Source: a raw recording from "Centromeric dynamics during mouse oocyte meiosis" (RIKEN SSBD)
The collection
Confocal time-lapses of mouse oocytes on SUMO, PIAS ligases, Sgo2 and PP2A at centromeres, and on centromeric cohesion.

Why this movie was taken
It is one recording of a set in which oocytes express either a Rec8 fragment that is, by its name, cleavable (Rec8f, this file) or a non-cleavable version (Rec8f(nc), other files). The fragment joins mEGFP to mCherry-CENP-C, which places both tags at kinetochores. By this design, a cut between the tags should part mEGFP from mCherry-CENP-C, so the two colours are meant to be compared; this is inferred from the names. Left panel: fluorescence, a maximum projection of 5 planes 3.9 µm apart; green is mEGFP and magenta mCherry, probably (the archive's colour key seems copied from another set). Right panel: transmitted light, middle plane only. The field is 35 µm; 165 frames, about 2.03 min apart, 0 to 332.8 min. The meiotic stage at the first frame is not recorded. Whole-field jumps are probably microscope re-centring. Images are smoothed with fixed contrast per channel, so a weak channel can show mostly background; bleaching is uncorrected, so dimming alone is ambiguous.

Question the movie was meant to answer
Do the green and magenta signals at kinetochores change relative to each other during meiosis, and if so, when?

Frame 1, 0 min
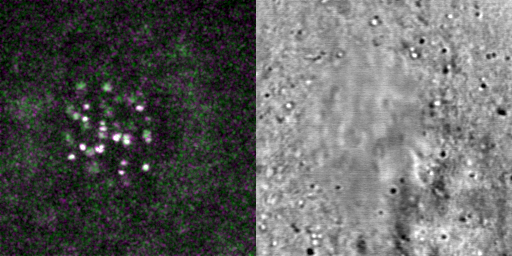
The system is a mouse oocyte in meiosis, in which cohesin containing Rec8 holds chromosomes together. In other work, separase cuts Rec8 along chromosome arms at anaphase I, releasing homologues, while Sgo2-PP2A keeps centromeric Rec8 dephosphorylated and resistant, so sister chromatids stay joined until meiosis II. Before anaphase, securin and cyclin B1-Cdk1 restrain separase. Here a Rec8 fragment apparently links mEGFP to mCherry-CENP-C, making each kinetochore a local reporter of cleavage: a cut should free mEGFP while mCherry stays bound, so a falling mEGFP-to-mCherry ratio is the informative change.

At this moment most bright kinetochores carry both tags, as expected if much of the reporter is intact. Some fainter ones look richer in mEGFP, which may reflect weak mCherry signal rather than biology. About 25 to 30 foci are resolved in a cluster 11 to 13 µm across, fewer than the 40 sister-kinetochore pairs of 20 bivalents, probably through overlap and missed depth. The kinetochores form neither a tight plate nor two separated sets. They lie in a granule-poor zone that probably holds chromosomes and spindle, with no clear nuclear envelope or nucleolus in this plane. Prometaphase I is therefore likely, before anaphase, though the stage is not proven.

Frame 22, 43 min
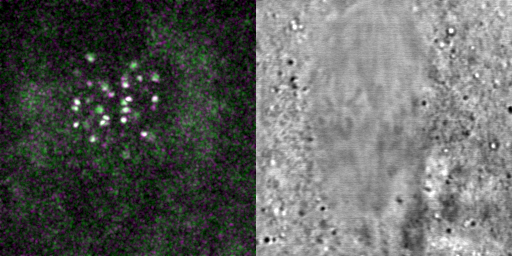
The oocyte is still holding its homologues together before anaphase I, while its spindle probably becomes longer and more clearly bipolar. The granule-poor zone has extended from roughly 20-23 to nearly 30 µm and gained straighter sides, with faint lengthwise streaks from about 28 min. Microtubule bundles excluding granules could produce this, though tilt into the imaged plane could exaggerate the lengthening, and microtubules are not labelled.

The kinetochores stay near the middle of this zone, scattered over about 11 µm. They rearrange between frames but form neither a flat plate nor two departing sets. Bivalents are probably being pulled and reoriented as attachments form and correct, which supports the earlier prometaphase I reading.

Bright kinetochores keep both mEGFP and mCherry-CENP-C throughout. The variation in tint among fainter foci comes and goes, with no sustained mEGFP loss. The reporter therefore gives no visible sign of cleavage, as expected if separase is still restrained.

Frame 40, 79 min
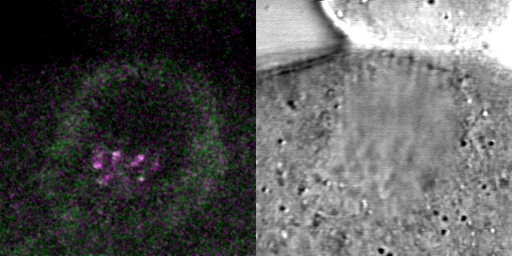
The oocyte goes through anaphase I, and both homologue sets lose mEGFP relative to mCherry-CENP-C as they part. Both tags stay balanced through 65 min, with kinetochores spread over 11-12 to about 16 µm. At 67 min the spread widens along the spindle and the mEGFP share starts to fall; by 69 min there are two sets about 16 µm apart, and by 75 min about 22 µm apart. Over these 6-8 min the mEGFP-to-mCherry ratio drops to roughly half at both sets. Bleaching poorly explains so abrupt a change after an hour of stability, and in an oocyte of the same collection carrying the non-cleavable fragment both tags stay together through anaphase I. Separase has therefore probably become active and cut the Rec8 fragment, presumably after APC/C removed securin and cyclin B1. Sgo2-PP2A evidently does not fully protect this reporter, perhaps because CENP-C holds it outside the protected centromere.

The cortex bulges over the outer set at 69 min and a furrow cuts in beneath it from 71 min. At 71-75 min that set lies in the bulge, which is the forming first polar body, and by 79 min a boundary crosses the whole imaged plane between it and the oocyte. In other mouse oocytes, the loss of Cdk1 activity at anaphase pushes the spindle into the cortex and makes it protrude (PMC6168559). Anaphase so soon means the 43 min stage was probably late prometaphase or metaphase I.

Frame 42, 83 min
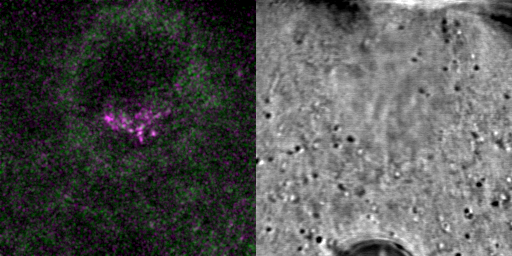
The oocyte appears to be in late anaphase or telophase I, with its retained chromosome set gathered and no longer travelling fast. The kinetochores stay about 15 µm beneath the cortex through 79, 81 and 83 min even as the field is re-centred. From looser groups at 79 min, they draw into a dense curved band about 9 µm wide, probably as dyads (sister pairs) collect toward the inner spindle pole. The extra foci could partly come from a shift in depth.

The band is strongly mCherry-CENP-C rich, with only a few foci keeping visible mEGFP. The lost signal has not returned, as expected if separase cut the reporter; dimming of both tags by bleaching would not look like this.

Faint streaks, probably microtubules, still run through the kinetochore region. Granules now appear in the clear zone between the set and the cortex, perhaps as the midzone narrows during cytokinesis, although tilt could do the same. The first polar body, with the other set, has left the field of view.

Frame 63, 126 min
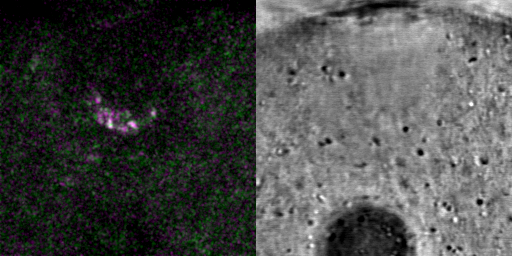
The oocyte is probably leaving anaphase I and entering meiosis II, because its kinetochores regain mEGFP. The retained set stays strongly mCherry-CENP-C rich through 97 min, when the mEGFP-to-mCherry ratio is still less than half its starting value. Foci carrying both tags reappear from about 101-106 min, and by 118-126 min most bright foci do, with the ratio near 0.8. mEGFP roughly doubles at the foci while mCherry falls only modestly, so bleaching or loss of mCherry is a minor part of the shift. Probably separase is restrained again as securin and cyclin B1 reaccumulate, so newly made, uncut reporter can replace cut copies; other sensors likewise show separase switched off as oocytes pass into meiosis II (PMC9656630). mEGFP maturing faster than mCherry could exaggerate the recovery.

The kinetochores remain a curved band 8-9 µm wide and 14-15 µm beneath the cortex, without sister separation or a flat metaphase plate. Fewer, coarser foci suggest clustering of dyads.

The granule-poor zone still joins the set to the cortex, weakening my earlier suggestion that granules were entering a narrowing midzone. The polar body lies out of view.

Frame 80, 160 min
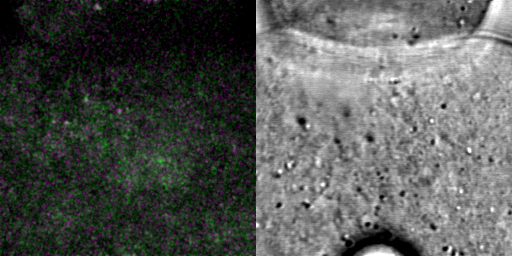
The oocyte is probably early in meiosis II, with sister kinetochores still paired and the first polar body beside it. From 126 to 142 min the retained set opens from a curved band into a straighter, oblique row about 10 µm long. Dyads are probably being rearranged as microtubules form a second spindle, though a tilted band would look similar.

Most bright kinetochores carry both mEGFP and mCherry-CENP-C through 142 min, so the recovered reporter shows no second cleavage. After 148 min the foci become sparse and both tags fade together. The imaged depth clearly shifts, so the near-absence of foci at 160 min is more likely lost focus than separase activity or anaphase II.

The granular polar body comes back into view against the oocyte from 142 min, with a distinct boundary by 160 min. One or two foci lie within it, as expected of the cell that took the other homologue set at anaphase I. Its absence in between was therefore probably a matter of framing and imaging plane. Cytokinesis looks complete in this plane, but a narrow connection elsewhere cannot be excluded.

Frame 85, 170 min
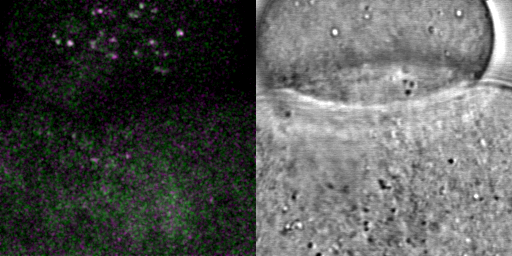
The first polar body now shows the homologue set it received at anaphase I. As more of it comes into view at 164, 166 and 170 min, about 15-20 kinetochores appear inside it, so the sudden appearance reflects framing and depth rather than new assembly. They are scattered over roughly 17 µm without a plate, suggesting that no tight bipolar spindle is aligning them. At some 32 µm wide, the polar body is probably of ordinary size: in other mouse oocytes its width averages 41-43% of the oocyte's diameter, and only those above 50% count as large (PMC7341875).

Many polar-body kinetochores carry both mEGFP and mCherry-CENP-C, while others look mCherry-rich. This same set was mCherry-rich at 69-75 min, with about half the mEGFP share it shows now, so it has regained mEGFP as the oocyte's set did. New uncut copies have probably been made here too from inherited mRNA, or uncut protein carried in with the cytoplasm has bound, with separase no longer active enough to cut them.

The oocyte's own kinetochores return weakly at 162, 166 and 168 min, supporting lost focus at 160 min. They lie near a smooth subcortical zone, probably the second spindle, with no sign of anaphase II.

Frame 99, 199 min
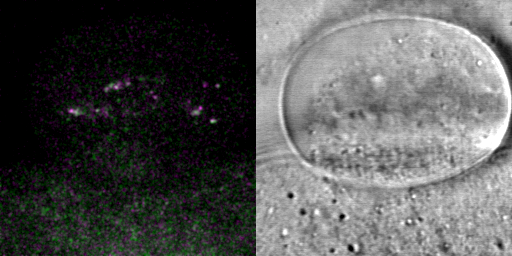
The first polar body is letting its chromosomes gather into separate groups rather than aligning them for another division. At 175 min its kinetochores are loosely scattered. From 181 min a dense group forms toward one side, and by 195-199 min the visible foci lie mainly in a few clusters. The whole set still spans about 19-23 µm, so the grouping is local. Disorganised or remnant microtubules probably draw neighbours together without a shared bipolar spindle, although drift in depth also changes which foci are seen, and their fewer, weaker signals at the end.

Most bright clusters keep both mEGFP and mCherry-CENP-C. The mCherry-rich tint of individual foci fluctuates, so the reporter gives no clear sign of another wave of cleavage. The polar body remains one rounded cell, about 31 by 23 µm at 199 min, with no furrow.

The oocyte's own kinetochores are mostly lost after 175 min as the depth changes. At 191 min, however, a granule-poor zone about 13 µm across returns beneath the polar body, with perhaps ten faint foci near its inner side. This fits a second spindle still holding the retained set, but the foci are too weak to show alignment or a dependable tag ratio, so metaphase II arrest is unconfirmed.

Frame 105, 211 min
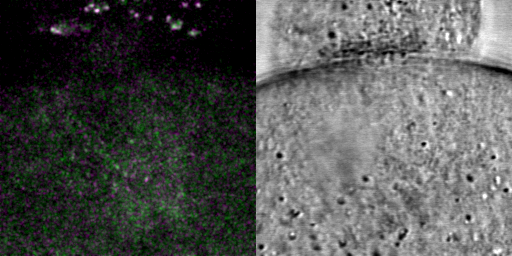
The first polar body is holding its chromosomes in stable groups rather than starting another division. From 199 to 211 min the same kinetochore clusters keep nearly the same order and spacing, still spread over about 20-22 µm, without a plate or furrow. This supports local bundling without a shared bipolar spindle. From 209 min both mEGFP and mCherry-CENP-C brighten together as the imaged depth changes, so the kinetochores are better seen, and give no sign of new cleavage or reporter recovery.

The same shift brings back the oocyte's granule-poor zone, about 10 µm across and beginning some 5 µm beneath the cortex. Microtubules of a second spindle could be excluding granules there. A few faint foci beside it may be the retained chromosomes, but they are too weak to show alignment or a tag ratio, so metaphase II arrest remains unconfirmed.

The boundary between the two cells looks continuous at 209-211 min, further supporting completed cytokinesis.

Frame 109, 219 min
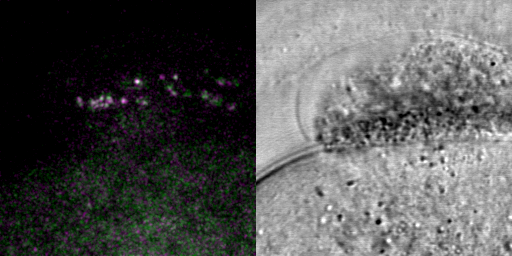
The oocyte keeps one retained chromosome set inside its second spindle, with no sign of anaphase II. At 215 min, the one time point when this set is in view, about ten small kinetochores lie within the granule-poor zone, roughly 11-17 µm beneath the cortex and spread over about 8 by 7 µm. This strengthens the second-spindle interpretation and corrects my 211 min placement of the foci beside the zone. No flat plate is evident, so the oocyte may be in prometaphase II, although a tilted plate could look similar. Several foci carry both mEGFP and mCherry-CENP-C; they are too dim for a reliable ratio but show no obvious second cleavage.

The polar body's clusters still span 21-22 µm in a similar order with both tags, without a plate or furrow. Its granules are densest beside the oocyte. A clear rim about 3 µm wide borders its outer side, probably organelle-free cytoplasm or a membrane bleb, though it could be space beneath the zona.

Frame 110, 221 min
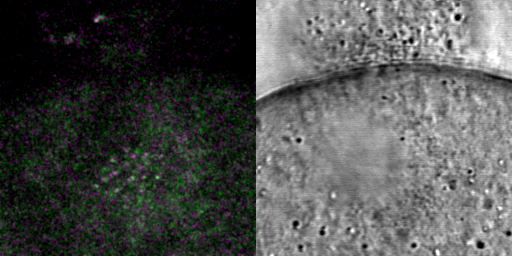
The oocyte still holds its whole retained chromosome set together in meiosis II. Re-centring and a depth shift, rather than movement within the cell, bring about 20 small, separate kinetochores into view. That number fits 20 dyads, though overlap and noise make the count approximate. They are spread over about 9 by 6 µm, some 11-17 µm beneath the cortex, close to their 215 min position, with no second set moving away. The clustered dyads of 126 min have therefore dispersed, probably as second-spindle microtubules attach to them individually. The arrangement suits prometaphase II, but a metaphase plate seen nearly face-on could look the same.

The kinetochores overlap the inner side of a granule-poor zone about 12-13 µm across, which supports its being the spindle region. mEGFP and mCherry-CENP-C both remain detectable, without set-wide mEGFP loss, but are too weak to exclude partial cleavage.

The oocyte's cortex runs unbroken beneath the polar body, again consistent with completed cytokinesis. Most polar-body kinetochores are out of view.

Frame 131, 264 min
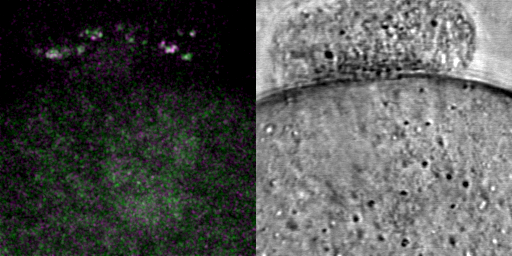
The first polar body stays quiescent as one cell, its chromosomes held in the same stable groups. From 227 to 264 min its kinetochore clusters keep their order along a shallow arc about 21 µm wide, without a plate, directed separation or furrow, as local bundling without a shared bipolar spindle would predict. Many clusters carry both mEGFP and mCherry-CENP-C. The tint of single foci varies between frames, but there is no set-wide mEGFP loss to suggest renewed separase activity.

A thin, curved boundary encloses the polar body's clear rim from 227 to 244 min and meets the oocyte at their contact. This favours organelle-free cytoplasm inside a membrane bleb over the sub-zonal space I allowed at 219 min. Its later absence probably reflects depth.

The oocyte still keeps its retained set together, though depth shifts hide it most of the time. At 254 min the granule-poor zone returns with about ten dim kinetochores some 12-19 µm beneath the cortex, much as at 221 min, with no departing set or second polar body. This fits continued meiosis II without anaphase II, but no plate can be judged, so prometaphase and metaphase II remain open. The deeper diffuse signal is probably unbound reporter.

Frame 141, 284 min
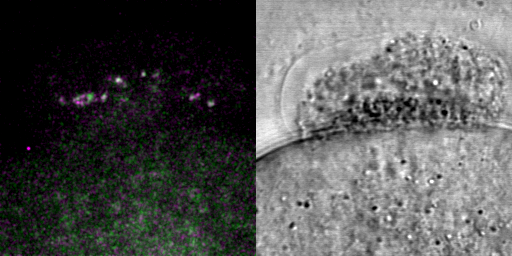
The first polar body remains quiescent while enclosed by a cytoplasmic bleb that its chromosomes and granules do not enter. At 268, 278 and 284 min a thin boundary arcs over a clear rim 3-4 µm wide and curves back to the oocyte's surface. The rim fades in frames between, as the granules also change, so its coming and going reflects imaging depth. This supports the bleb reading; membrane has probably detached from the cortical actin and let fluid cytoplasm push out, leaving organelles behind.

Inside the granular part, the kinetochore groups keep their order over about 20-21 µm, with no plate or furrow. Most visible clusters carry both mEGFP and mCherry-CENP-C; the dimmer, sparser foci at 284 min show no selective mEGFP loss and so no new cleavage.

The oocyte's retained kinetochores show through only briefly: at 266 and 282 min a handful of dim foci carrying both tags lie roughly 12-18 µm beneath the cortex, near their earlier place. No departing set or second polar body appears, so anaphase II remains unlikely, but too few foci are seen to judge a plate. The diffuse, mEGFP-richer signal around them is probably unbound reporter, perhaps including cut fragment.

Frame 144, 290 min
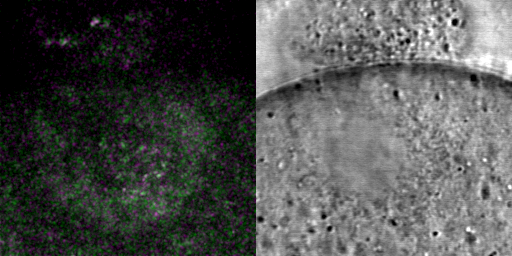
The oocyte still holds its retained chromosomes together in meiosis II, with no visible anaphase II. A depth shift at 290 min brings back roughly 10-15 dim kinetochores, spread over 8-9 µm and about 12-21 µm beneath the cortex. They overlap the inner side of a granule-poor zone some 12 µm across, much as at 221 min, and no departing set or second polar body is visible. This persistence over 69 min fits continued restraint of separase, probably with a second spindle in place. Without a clear plate, however, prometaphase II and a tilted metaphase II remain possible. Both mEGFP and mCherry-CENP-C are detectable, too faintly for a reliable ratio.

The diffuse signal is weaker over part of the spindle zone than around it. Freely soluble reporter should enter a spindle, so some of what I called unbound reporter may instead be organelle-associated signal or autofluorescence.

The polar body's clusters and bleb persist through 288 min; their partial loss at 290 min reflects depth and framing.

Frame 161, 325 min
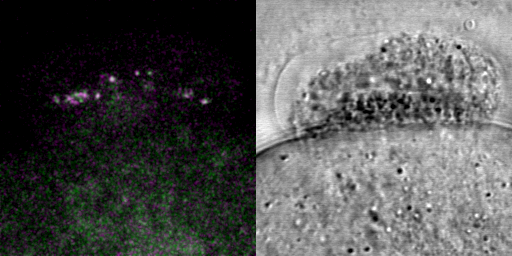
The first polar body remains a single quiescent cell, holding its chromosomes in the same groups. From 296 to 325 min its kinetochore clusters keep nearly the same order along a shallow arc 20-21 µm wide, without a plate, directed separation or furrow. Most visible clusters keep both mEGFP and mCherry-CENP-C, so there is no sign of new separase cleavage there.

Re-centring now shows almost the whole polar body, lying flat against the oocyte. It is about 29 by 13 µm plus the persistent bleb, against 31 by 23 µm at 199 min. The taller, smooth outline gave way to this flatter one between 207 and 213 min, as the imaged depth changed, so the difference is mainly one of plane rather than gradual flattening. The kinetochores lie mostly along the outer edge of its densest granules, suggesting that chromosomes and organelles have settled into separate layers.

The oocyte's granule-poor zone is last clearly in view at 298 min, with about ten dim kinetochores some 11-19 µm beneath the cortex and no second set moving away; only a few doubtful foci follow, around 317 min. The retained chromosomes thus stay together to about 298 min, and no second polar body appears, but the later frames cannot test continued metaphase II arrest.

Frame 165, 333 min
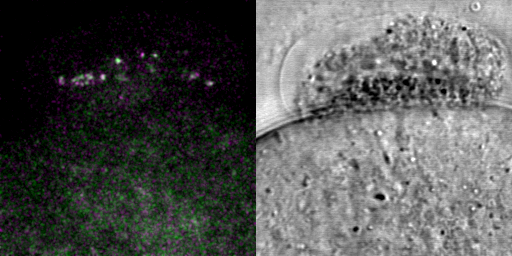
The first polar body ends the recording as a single quiescent cell, with its chromosomes still in stable groups. Its kinetochore clusters briefly change pattern at 327 min, when the bleb and densest granules also vanish, but by 333 min they regain nearly the same order along a 20 µm arc, so this was a depth shift. Without the dense granules in that plane, the layering I proposed at 325 min looks local and is weakly supported, since kinetochores are projected through several planes.

Most clusters keep both mEGFP and mCherry-CENP-C. One focus turns mEGFP-rich and a neighbour mCherry-rich by 333 min; these opposite, isolated changes do not suggest renewed cleavage.

The oocyte shows only diffuse signal beneath an unbroken cortex, so its final meiotic stage remains untested. Across the movie, the one clear mEGFP loss began around 67 min and was well advanced by 71-75 min, at anaphase I, in both separating homologue sets. Partial recovery from about 101-106 min in the oocyte, and by 170 min in the polar body, probably reflects new, uncut reporter, rather than restored cohesin.

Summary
The oocyte holds homologues together with Rec8 cohesin until separase is released from inhibition at anaphase I; the Rec8 fragment probably reports that release at kinetochores. From 0 to about 65 min, scattered kinetochores keep mEGFP and mCherry-CENP-C in balance, fitting prometaphase to metaphase I. At 67-75 min, two homologue sets part to about 22 µm and both become mCherry-rich, probably because separase cuts the reporter. The outer set enters the forming first polar body, and by 79 min a boundary crosses the plane between the two cells. The retained set gathers about 15 µm beneath the cortex. Its mEGFP partly returns from about 101-106 min, clearly by 118-126 min, probably as new uncut reporter arrives while separase is restrained again. About 20 dim, separate kinetochores lie in the presumed second spindle at 221 min, and some remain together in brief views to about 298 min, fitting meiosis II without visible anaphase II. In the polar body, kinetochores again carry both tags by 170 min, gather into clusters by 195-199 min and keep their order to 333 min, without another division.

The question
Yes: the signals change relative to each other, at anaphase I. The mEGFP-to-mCherry ratio is steady to 65 min, starts to fall at 67 min and is about half by 75 min in both separating sets; the retained set stays mCherry-rich through 97 min. Other oocytes of the collection back the cleavage reading. One with the non-cleavable fragment keeps both tags together through anaphase I. A second cleavable oocyte (L1) repeats the loss and the recovery. A third (L11), which does not divide, keeps a steady ratio for the whole recording, against bleaching. A fourth (L10) shows only a weak dip, so the size of the effect varies. The ratio partly reverses at 101-126 min, mainly through rising mEGFP. No later set-wide mEGFP loss is visible, but the oocyte's kinetochores are often out of view or too dim after 148 min. The movie does not show when endogenous Rec8 is cut.

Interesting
1. Polar-body kinetochores keep their clustered order from about 199 to 333 min. Remnant microtubules or chromatin bundling may hold them without a shared bipolar spindle. The stability is well supported; the cause is a guess. Labelling tubulin and DNA, then depolymerising microtubules, would test it.

2. The retained kinetochores form a curved band at 126 min but appear as separate foci over about 9 by 6 µm at 221 min. Second-spindle assembly may disperse clustered dyads. I am moderately sure they dispersed, since a changed viewing angle could mimic part of it. Full-depth imaging with labelled tubulin, with and without nocodazole, would test this.

3. The polar-body set loses mEGFP at 69-75 min and carries both tags again by 170 min, as the oocyte's set does. New reporter is probably made and loaded in both cells, so separase seems to fall inactive in both. The loss and return are fairly certain; the source is a guess, since uncut protein could also come in with the cytoplasm. Blocking translation just after anaphase, or bleaching mEGFP in one cell, would test it.

